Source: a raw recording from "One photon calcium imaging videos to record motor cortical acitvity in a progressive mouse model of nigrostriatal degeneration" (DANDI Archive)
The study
MitoPark mice progressively lose nigrostriatal dopamine neurons. The authors imaged primary motor cortex (M1) in MitoPark and control mice at several ages during a reach-to-grasp task, to study cortical activity and skilled movement as striatal dopamine declines.

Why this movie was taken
It is one of many recordings in this longitudinal collection, not chosen for its content: MitoPark mouse ncb1895, 14-week age point, freely moving. Viral CaMKII-GCaMP6f, in M1 opposite the dominant paw, brightens as calcium rises when neurons fire; cells are listed as layer 5 intratelencephalic. A head-mounted one-photon microscope views M1 from the side through a prism lens. Left: fluorescence with out-of-focus glow; blood vessels look dark. Right: local dF/F with field-wide changes removed, zeroed at each pixel's 25th percentile, -0.6% (black) to +7.0% (white); vessel edges can also show through motion or width changes. Raw 20 Hz frames were averaged by seven (about 0.35 s per frame), blurring fast events; 171 frames cover 0-59.45 s, an excerpt of a longer session. No motion or bleaching correction was applied here. Reach times and scale are not given; the view may be rotated or mirrored.

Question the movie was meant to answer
Which places in this M1 field change in calcium signal over the minute, when, and are changes isolated or shared?

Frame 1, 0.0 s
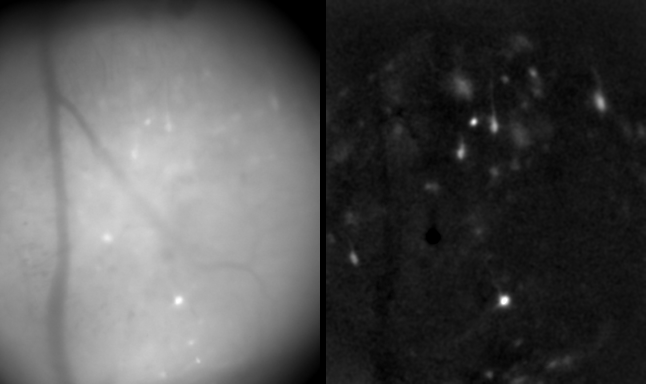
Layer 5 pyramidal neurons of M1 are already unevenly active as the recording opens. Intratelencephalic cells like these exchange signals with other cortical areas and drive both striata. Basal ganglia output returns to M1 through the thalamus, so losing nigrostriatal dopamine could alter when they fire, and which fire together, during reaching. In each neuron, spikes open voltage-gated calcium channels; calcium binds GCaMP6f, which brightens quickly and dims over hundreds of milliseconds, so sustained brightness suggests repeated firing.

The prism shows the neurons in profile. Several active cells are teardrop-shaped somata tapering into a thin process, probably the apical dendrite, and these point the same way, presumably toward the pia. A large vessel runs roughly parallel to them and gives off an oblique branch.

About half a dozen somata are clearly above their own baselines, including a loose group of three beside the branch and a very bright cell deeper. Broader, blurred patches probably come from out-of-focus cells or neuropil. One cell, bright in raw fluorescence, appears as a black disc in dF/F: it is below its own 25th percentile, so it should be brighter for most of the minute. One frame cannot show whether the active cells started together, and no reach can be assigned.

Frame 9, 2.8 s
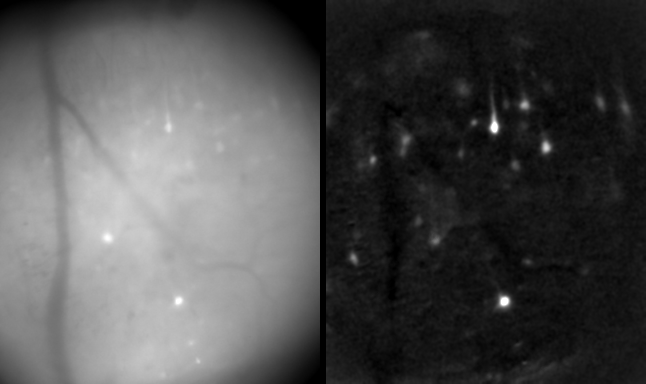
Firing passes from some layer 5 neurons to others rather than rising across the field together. In the trio beside the oblique branch, one neuron climbs from about 1 s and stays bright, its presumed apical dendrite lit as well, while its two neighbours fade smoothly with time constants of about 2-3 s. That is slower than a single GCaMP6f transient. Their firing may have tapered off, but slow removal of calcium after an earlier burst would give the same smooth fall.

Another pyramidal neuron switches on at about 1 s, soma and process together, as expected if back-propagating spikes or dendritic calcium spikes load the dendrite. Further cells join by 2.4-2.8 s, including some near the large vessel, as a cell at the far side declines. The formerly dark cell recovers to its usual calcium range by about 1.4 s, and the bright deep cell stays high.

Neighbours therefore diverge, though separate onsets could still share slower input. Dark vessel edges come and go, suggesting small movements, so the faint patch near the recovered cell is uncertain.

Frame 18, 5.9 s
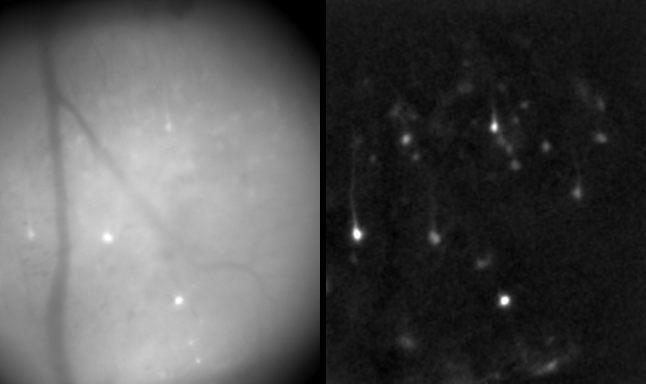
The set of active layer 5 neurons turns over, with new cells starting one at a time as others decline, though nothing shows that one cell drives the next. Across the large vessel, a pyramidal neuron that was faint at 3.8 s brightens sharply by 4.2 s and stays high to 5.9 s, its long, presumed apical dendrite lit with it. Calcium staying high for nearly 2 s suggests repeated spiking, probably carried into the dendrite by back-propagation, though dendritic spikes are possible.

Meanwhile the earlier bright neuron with a lit dendrite dims gradually from about 4.5 s, as do several cells around it. Slowing spikes or slow calcium clearance after firing stops could both do this. Other cells join later: one at the far side from 4.9 s, one beside the oblique branch by 5.6 s. At 5.9 s the formerly dark cell rises above baseline with a faint process, which movement alone would not easily explain, unlike its paired dark and bright edges at 4.9 s.

The deep cell remains high throughout. These staggered onsets argue against one shared burst, but not against common slower drive.

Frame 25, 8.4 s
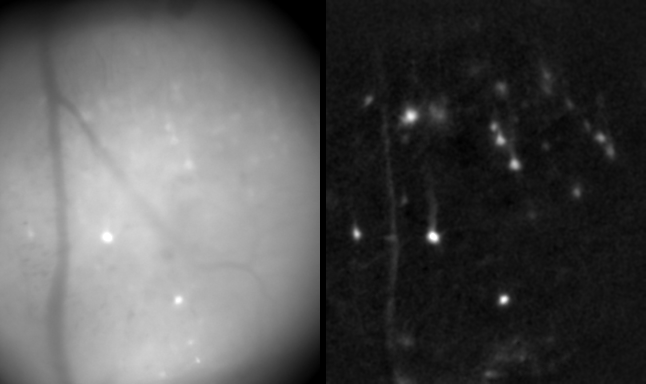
Several layer 5 neurons ramp up over the same one to two seconds while their close neighbours wind down. The formerly dark cell becomes one of the brightest somata in two steps, not one climb: calcium jumps from 5.6 to 6.6 s with its presumed apical dendrite lit, the dendrite then weakens while the soma holds, and both jump again by 8.4 s. Two bursts of spikes, the second landing before the soma has cleared the first, would explain this, and they confirm that the faint rise at 5.9 s was activity. Over the same period one neuron near the oblique branch brightens strongly as the one just below it fades.

In a tight row of cells, the leading bright neuron and its dendrite keep dimming as two deeper neighbours brighten in steps. The cell across the large vessel also declines. Its dendrite falls to half in about 1 s, faster than the soma even relative to its own peak, so quicker clearance from a thin process is likelier than poor detection alone. At the far side, a second cell joins its active neighbour by about 8 s.

The line along the large vessel, dark at 6.3 s and bright by 8.4 s, is probably vessel movement or an optical change rather than neural activity.

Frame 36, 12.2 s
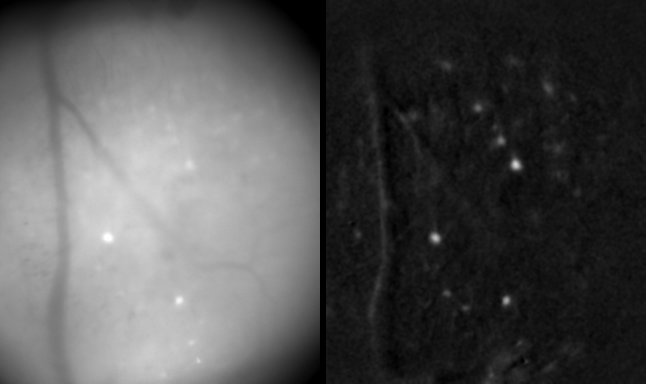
Much of the active layer 5 set declines over these four seconds, but each cell keeps its own pace and others are still starting. The far-side pair fades first, mostly by about 10 s, while another far-side neuron, nearer the presumed pia, brightens and peaks at about 10 s. The neuron near the oblique branch and the one across the large vessel decline gradually until nearly lost at 12.2 s. The formerly dark cell loses its distal dendritic signal by 9.1 s, while its soma dims slowly and stays bright. These smooth falls over seconds could be slowing spiking, or calcium clearing slowly from each soma after its burst, so they need no withdrawal of a common drive.

The tight row diverges again: its deepest neuron brightens after 9.8 s, and the one above it rebounds at 10.5 s before fading. The deep cell, already declining since about 6 s, has lost roughly half its signal by 12.2 s. A few weaker cells join late, including one above the row, brightest at 11.9 s, and two small spots between the formerly dark cell and the deep cell.

Paired bright and dark vessel edges at 12.2 s indicate tissue movement, so the faintest newcomers remain uncertain.

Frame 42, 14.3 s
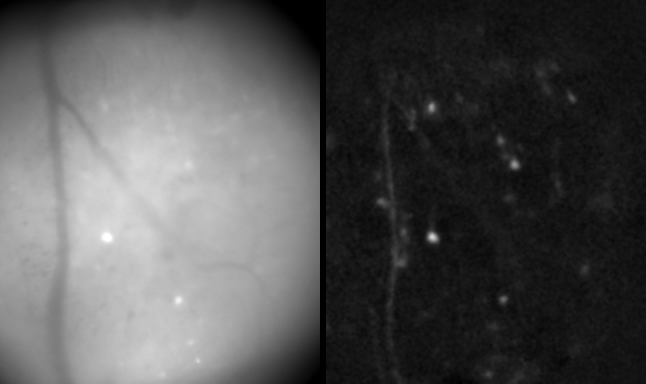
A scattered subset of layer 5 neurons starts firing in brief, overlapping bursts. Near the origin of the oblique branch, one neuron brightens from 12.6 s and peaks around 13.3-13.6 s; two neighbours rise with it, thin processes included. Over the same second the formerly dark cell reverses its decline and its presumed apical dendrite fills to some length by 12.9 s, while weaker cells at the far side also join. Soma and dendrite lighting together favours real spiking over movement. About seven cells start within this second, where about four would be expected if each fired on its own, so common input, perhaps thalamic or cortical, is possible but chance overlap is not excluded.

The activity is selective: the deepest neuron of the tight row dims gradually and the deep cell keeps fading. Most of the newly active cells weaken by 14.3 s, dendrites before somata.

A spot beside the large vessel appears at 13.3 s and persists, so it is probably a late-joining neuron. The patches lower along the vessel from 14.0 s are less certain, because its edges shift as they appear.

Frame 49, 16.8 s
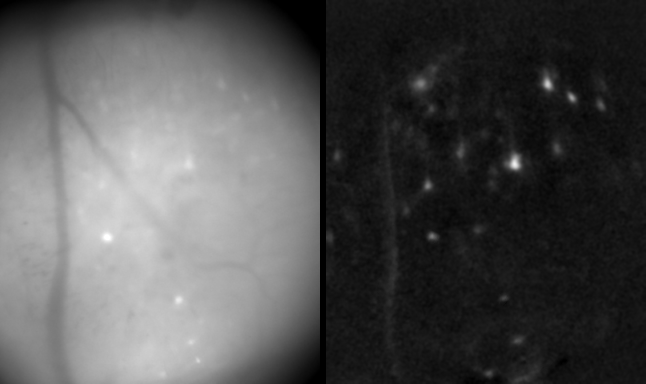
After a brief lull a partly different set of layer 5 neurons becomes active, with overlapping rather than simultaneous starts. Through 15.4 s the earlier bursts wind down: the neuron near the oblique branch's origin fades, and the formerly dark cell loses its dendritic signal and then dims steadily, with a time constant of about 3 s.

Three neurons at the far side then rise, the strongest from 15.4 s and all clear by 16.4 s. The deepest neuron of the tight row reverses its decline from about 16.1 s, and by 16.8 s its presumed apical dendrite is lit. These cells also brighten in raw fluorescence, so this is probably real spiking. Several weaker cells between the row and the large vessel join at 16.4-16.8 s.

About nine starts in these 1.4 s, where six or seven would be expected if the cells were independent, do not by themselves show common input. The three far-side neighbours rising together are the likeliest to share a drive. The formerly dark cell and deep cell keep falling. The diffuse glow near the vessel junction is probably an out-of-focus cell or neuropil.

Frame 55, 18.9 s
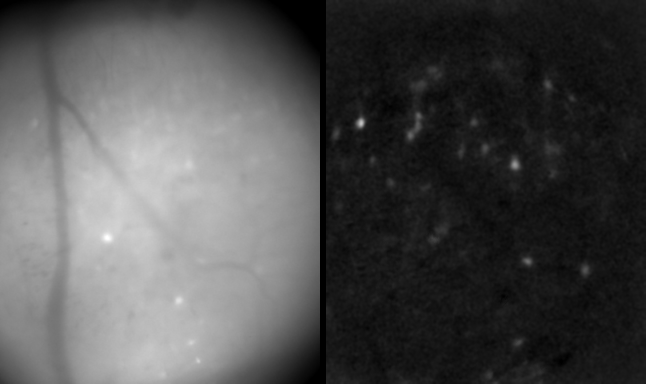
The overlapping bursts wind down and firing moves to a new, scattered set of layer 5 neurons. The three far-side cells fade from about 17.1 s, with the strongest lingering. The deepest neuron of the tight row loses its dendritic signal by about 17.8 s, while its soma dims smoothly over several seconds and is still bright at 18.9 s, as expected if a large soma clears calcium more slowly than a thin process; tapering spikes could add to it. A spot just below it appears at 17.8 s and is nearly gone by 18.5 s, perhaps a neuron firing one short burst.

Across the large vessel, a neuron brightens sharply by 18.2 s and stays high, also visible in raw fluorescence. Two deeper cells near the curved vessel emerge at 18.5-18.9 s, and two close neighbours beside the oblique branch, with a thin process, appear only at 18.9 s. These staggered starts look like turnover of independent cells, though the last few coincide closely enough to allow shared input.

The vessel-edge signal peaks at 17.5 s with dark flanks, indicating movement, but has gone by 18.5 s, so these later recruits are probably real.

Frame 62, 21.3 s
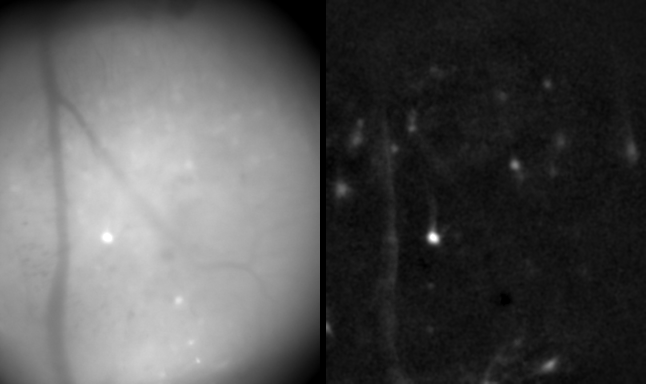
The formerly dark layer 5 neuron starts firing strongly again as much of the previous active set drops out. Its paired dark and bright edges at 19.2-19.6 s reflect tissue movement, but by 20.3 s its whole soma rises. It then climbs to the brightest in the field, in raw fluorescence too, while its presumed apical dendrite fills progressively by 21.3 s. Such a build-up suggests sustained spiking that loads the dendrite.

Beside the oblique branch, a soma and thin process are brightest at 20.3-20.6 s, then fade. The earlier neuron across the large vessel and the pair near the curved vessel dim, while other cells join across the large vessel from about 20.3 s and at the far side by 21.0 s. The deep cell has fallen below its baseline into a dark disc, so the drive remains selective.

The persistent signal along the large vessel loses its dark flank, so narrowing or residual displacement is likelier than neural activity.

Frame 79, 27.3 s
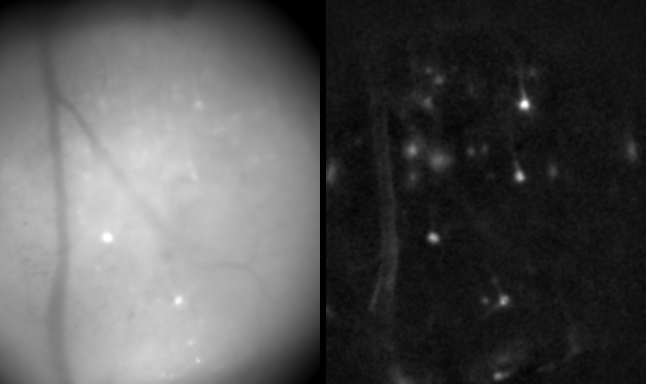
A quieter stretch gives way to overlapping activity that brings back the deep layer 5 neuron. A few cells still switch on briefly between 22 and 24 s, including the neuron near the oblique branch's origin that fired at 13 s. The formerly dark cell loses its dendritic signal and dims until about 25 s, and the cells across the large vessel fade, leaving mostly weak somata by 24.5 s.

Firing then rebuilds over about two seconds. A neuron in the area of the tight row brightens from 25.2 s, and the formerly dark cell rebounds briefly at 25.5-26 s. Another neuron, nearer the presumed pia, appears with its process by 26.2 s and is the brightest by 27.3 s, in raw fluorescence too. The deep cell's dark disc shrinks at 25.2 s, it is above baseline by 25.9 s, and thin processes show at 27.3 s. Diffuse patches near the oblique branch also strengthen, probably out-of-focus cells or neuropil. About 17 starts in these two seconds, where about nine would be expected from independent cells, make common input more plausible here than earlier, though not proven.

The large vessel brightens across its width from about 24 s without a measurable change in width, so altered blood absorption or focus fits better than a sideways shift or narrowing.

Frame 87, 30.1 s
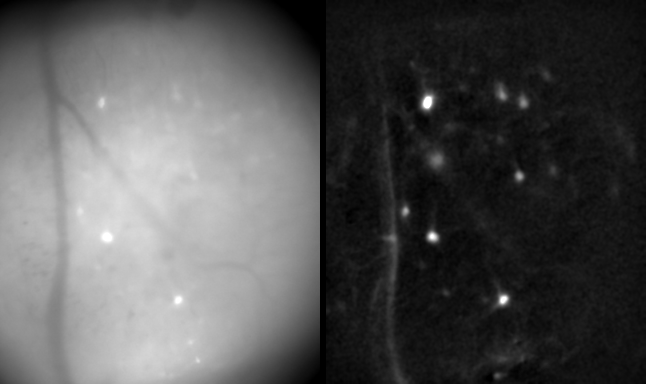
The leading neurons drop out one by one while other layer 5 neurons nearer the large vessel start. The neuron near the presumed pia fades by 28.3 s, and the one in the tight row holds its lit dendrite to about 29 s before dimming.

As the first of these declines, a neuron near the oblique branch's origin, next to but distinct from the one active at 13 and 22 s, rises steeply and is the brightest in the field from 28.7 s onward, in raw fluorescence too, so it is probably spiking repeatedly. A neuron beside the large vessel emerges at 28.7 s, and its long, thin presumed apical dendrite is lit by 29.7 s. The formerly dark cell, dim at 28.3 s, rebounds strongly by 29.4 s with its dendrite. The deep cell pauses at about 28 s and then climbs again, which suggests a renewed burst. The number of cells starting here is about what independent cells would give, so different burst times explain these overlaps as well as common input would.

The large vessel's signal switches between its full width and one edge, favouring movement or an optical change over neural activity.

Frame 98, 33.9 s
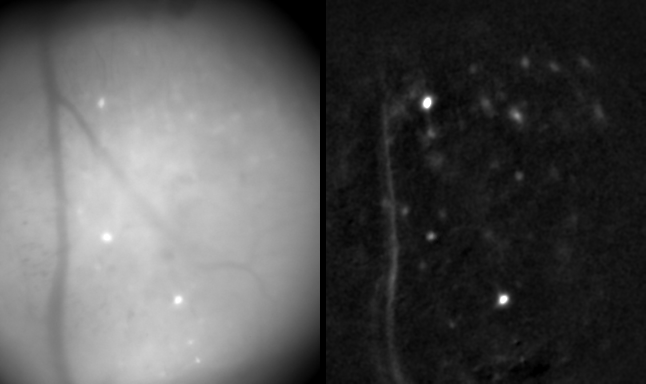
Most of the active layer 5 neurons decline over two to four seconds, while two stay strongly active. The formerly dark cell loses its dendritic signal by about 31.5 s and its soma keeps dimming, with a time constant of about 3-4 s. The neuron beside the large vessel, the pair nearer the presumed pia and the tight-row soma also fade, each smoothly, which fits slow somatic calcium clearance or slowing spiking. The neuron near the oblique branch's origin and the deep cell stay bright, probably still firing repeatedly, although their processes weaken, so their firing may be easing too.

New cells continue to start. A small neuron near the presumed pia lights at 30.4-31.1 s and fades. A soma just below the neuron near the branch's origin appears at 32.5 s, brightens by 33.2 s with a process pointing toward that neuron, then dims; a basal dendrite of the upper cell could contribute. Another neuron brightens over the same second and persists, and weak cells near the presumed pia and far side join by 33.9 s.

Movement is evident at 32.5 s, but the lasting, cell-shaped signals are probably real activity.

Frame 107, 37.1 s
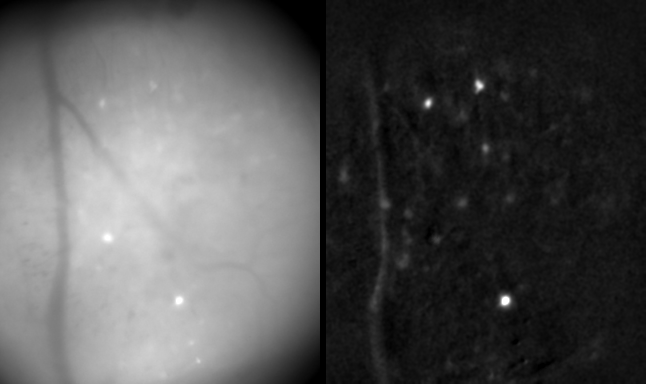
A new group of layer 5 neurons takes over while most of the previous set goes quiet. The far-side and near-pia cells fade by about 35 s. A pyramidal neuron nearer the presumed pia then appears at 34.6 s and is bright by 35.7 s, in raw fluorescence too. Its presumed apical dendrite lights at 35.7-36.4 s and fades by 37.1 s while its soma stays bright, so its spiking may be easing, with calcium leaving the thin process first.

A deeper neuron and one across the large vessel rise at about the same time, peak around 36 s and then dim. Brief common input could join them, but the count of starts here is only slightly above what independent cells would give. The deeper one brightens as its close neighbour, active at 34.3-35.0 s, fades. A spot on the large vessel at 36 s lies where one lit at 13 and 33 s, so it is probably a neuron. The neuron near the oblique branch's origin declines gradually, whereas the deep cell stays high.

The formerly dark cell fades towards baseline, but a tissue shift from 36.4 s, when the vessel signal switches edge, makes its dark rim and the faint late spots uncertain.

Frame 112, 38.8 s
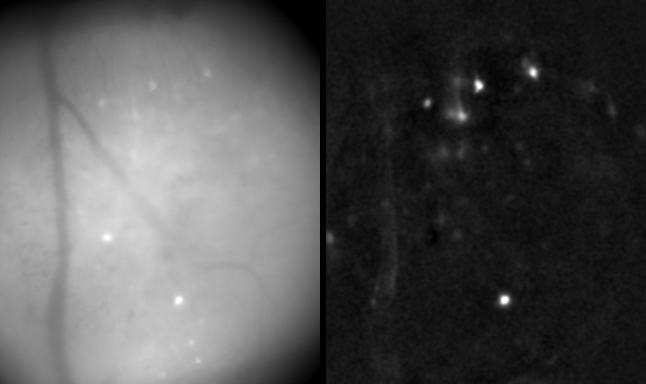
Layer 5 neurons nearer the presumed pia build up activity while activity deeper in the field fades. From 37.4 s two sites rise together: a neuron beyond the lingering near-pia cell, bright in raw fluorescence too by 38.8 s, and a blurred group between that cell and the one near the oblique branch's origin. The group's glow extends pia-ward with a thin process, probably apical dendrites mixed with out-of-focus cells or neuropil. Their climb over more than a second suggests repeated spiking. A common, perhaps local, input could start both, though two cells starting together can also be chance. The lingering near-pia cell loses more than half its signal by 38.1 s, then rebrightens sharply by 38.8 s, so it has fired a second burst.

The neuron near the branch's origin keeps declining, and weak cells along the large vessel fade. The deep cell stays high. The formerly dark cell becomes a dark disc again by 38.8 s, so its activity has probably fallen to its low range, although the vessel signal still switches edges, indicating movement or an optical change.

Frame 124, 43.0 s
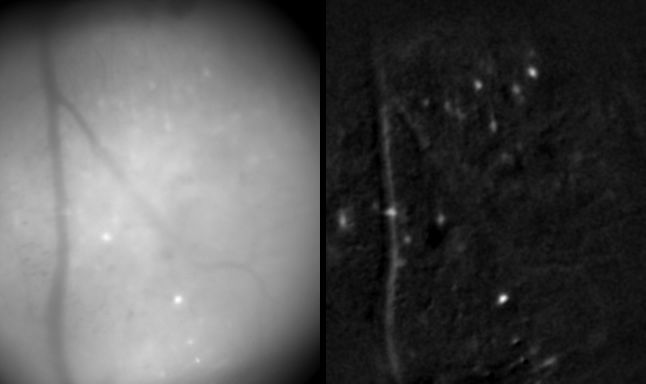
The near-pia activity continues as staggered bursts in neighbouring layer 5 neurons. The lingering near-pia cell peaks at 39.5-40.2 s, then fades, and the neuron beyond it dims and fires again, peaking at about 42.3 s. The blurred group now resolves into at least two adjacent somata: as one dims, the other rises from 40.2 s, peaks at 40.9 s with a long, sharply lit presumed apical dendrite, then declines. A slightly deeper neuron follows, soma and dendrite peaking around 41.6-42.3 s. It is the leading cell of the tight row, silent since its burst of the first seconds. Local excitation could link these cells, but shared or independent inputs at different times would look the same.

A neuron beside the vessel appears by 40.6 s, peaks at 40.9 s and dims by 42.3 s, and a small cell next to the formerly dark one strengthens from 41.6 s. The formerly dark cell stays below baseline. The deep cell, high at first, loses about a third of its signal by 43.0 s. At 43.0 s a tissue shift leaves most faint signals uncertain, although the new spot on the vessel's edge also shows in raw fluorescence and may be a neuron.

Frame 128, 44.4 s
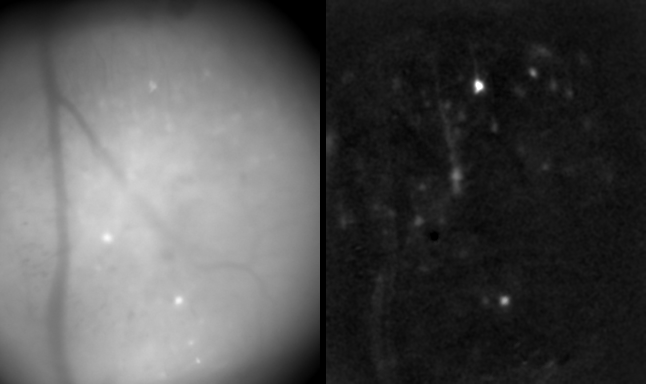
Two layer 5 neurons ramp up while most of the recently active set winds down. The lingering near-pia cell, bright at 36 and 40 s, fires a third burst: it climbs from about 43.4 s and dominates the field by 44.4 s, in raw fluorescence too, with a faint thin process lit, so it is probably spiking repeatedly. Beside the oblique branch, another neuron starts at about 44.1 s: its soma and long presumed apical dendrite brighten together, favouring back-propagating or dendritic spikes over movement. The short tail beneath it could be a basal dendrite or a second cell.

The other near-pia neurons and the cell across the large vessel fade gradually. Several near-pia spots outlast the 43.0 s tissue shift, so they were probably real activity. The spot on the vessel's edge also outlasts the drop in edge signal, supporting a neuron.

The formerly dark cell's disc shrinks at 44.4 s, suggesting early recovery, and weak spots appear near it and beside the deep cell, which stays active but dimmer. Few cells start together here, so the overlap needs no shared drive; the repeated bursts of one cell are the clearer pattern.

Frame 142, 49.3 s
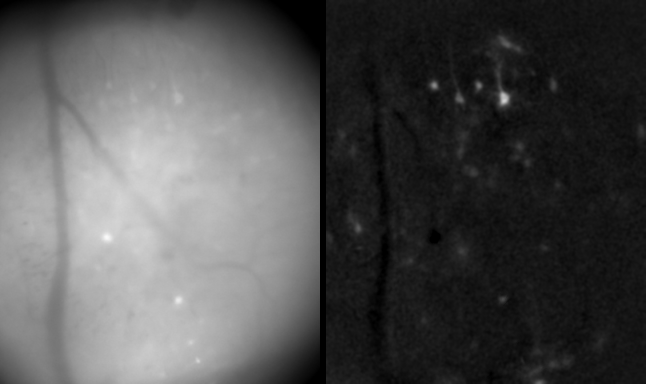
Activity near the presumed pia broadens, thins out, and then rebuilds in different layer 5 neurons. By 45.1 s, several near-pia cells and some beside the formerly dark cell join the dominant neuron. The neuron beside the oblique branch loses its dendritic signal after 46.2 s, whereas the dominant one stays bright to 46.9 s and then fades with a time constant of about 2.5 s, close to the fall after its earlier bursts. That repeat suggests the cell's own calcium clearance sets the pace more than slowing spikes.

After a sparse moment at 47.6 s, new cells emerge by 48.6 s. Two teardrop-shaped neurons then stand out at 49.3 s with lit presumed apical dendrites, the brighter also visible in raw fluorescence, so back-propagating or dendritic spikes are likely. They start within a second of each other, which allows shared input without requiring it. The pia-ward streak brightened before this soma, so it may be other dendrites rather than its tuft.

The deep cell fades towards baseline. The formerly dark cell's recovery was only brief: its disc is back by 46.9 s. The large vessel darkens at 46.9 and 49.3 s, suggesting movement or a change in absorption.

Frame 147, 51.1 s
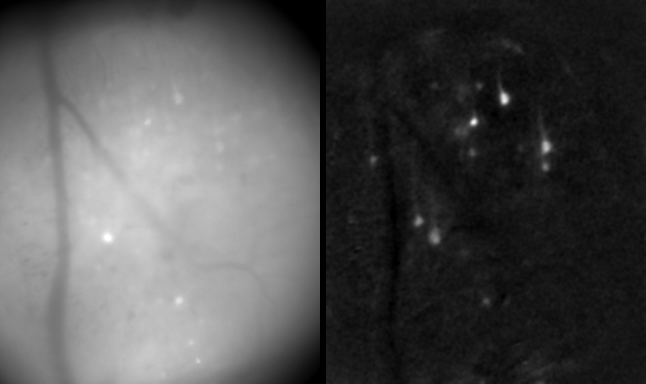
Activity spreads from the near-pia cells to layer 5 neurons deeper and at the far side, and this time it includes the formerly dark cell. Its disc shrinks at 49.7 s and is gone by 50.0 s; the soma is above baseline from 50.4 s, with a faint process by 50.7 s, while a small pia-ward neighbour climbs alongside it. At about 50.0 s a neuron lights below the brightest near-pia cell, and a far-side pair emerges and strengthens, a presumed apical dendrite lit above it. Both that neuron and the upper far-side cell were among those active in the first three seconds. Several cells start within about half a second across such distances, which is suggestive of common input but still within the overlap that independent cells produce.

The earlier leaders respond differently. One teardrop-shaped neuron fades by 50.0 s, whereas the brighter one peaks around 50 s and keeps a bright soma as its dendrite shortens, probably because calcium leaves the thin process sooner once its spiking eases.

The deep cell reaches baseline as a spot beside it persists, probably a neighbour. Vessel edges show movement at 50.7 s, so the new spot across the vessel at 51.1 s remains uncertain.

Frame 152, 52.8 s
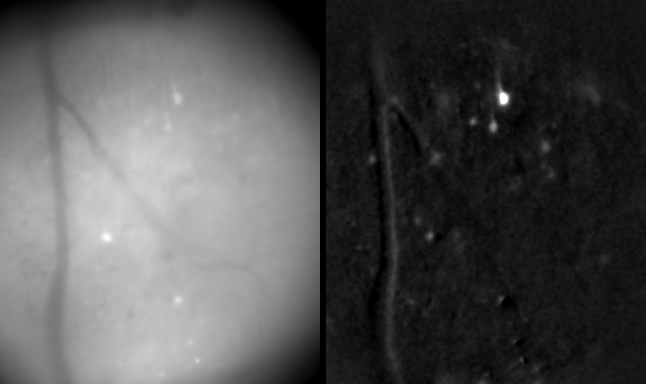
Activity declines across most of the recently recruited layer 5 neurons, then firing returns to a tight near-pia group. The far-side pair loses its dendritic signal by about 51.8 s and its somata keep dimming. The formerly dark cell and its pia-ward neighbour fade gradually, as slow clearance or slowing spikes would both produce.

The brighter teardrop-shaped neuron first dims until about 52.1 s, then rebounds sharply to the brightest in the field by 52.8 s, with its presumed apical dendrite refilled. Just deeper, the tight row's leading neuron, active in the first seconds and again at 42 s, emerges faintly at 52.1 s and is clear with its thin process by 52.5 s, in raw fluorescence too, while its close neighbour from the early trio fades. The paired onset may reflect shared, local input that still selects between adjacent cells, but one pairing cannot exclude coincidence.

The uncertain spot across the vessel strengthens to about 51.8 s before fading, so it was probably a neuron. At 52.8 s tissue shifts: vessel edges and the deep cell show paired bright and dark rims, leaving the blurred spot beside the oblique branch uncertain.

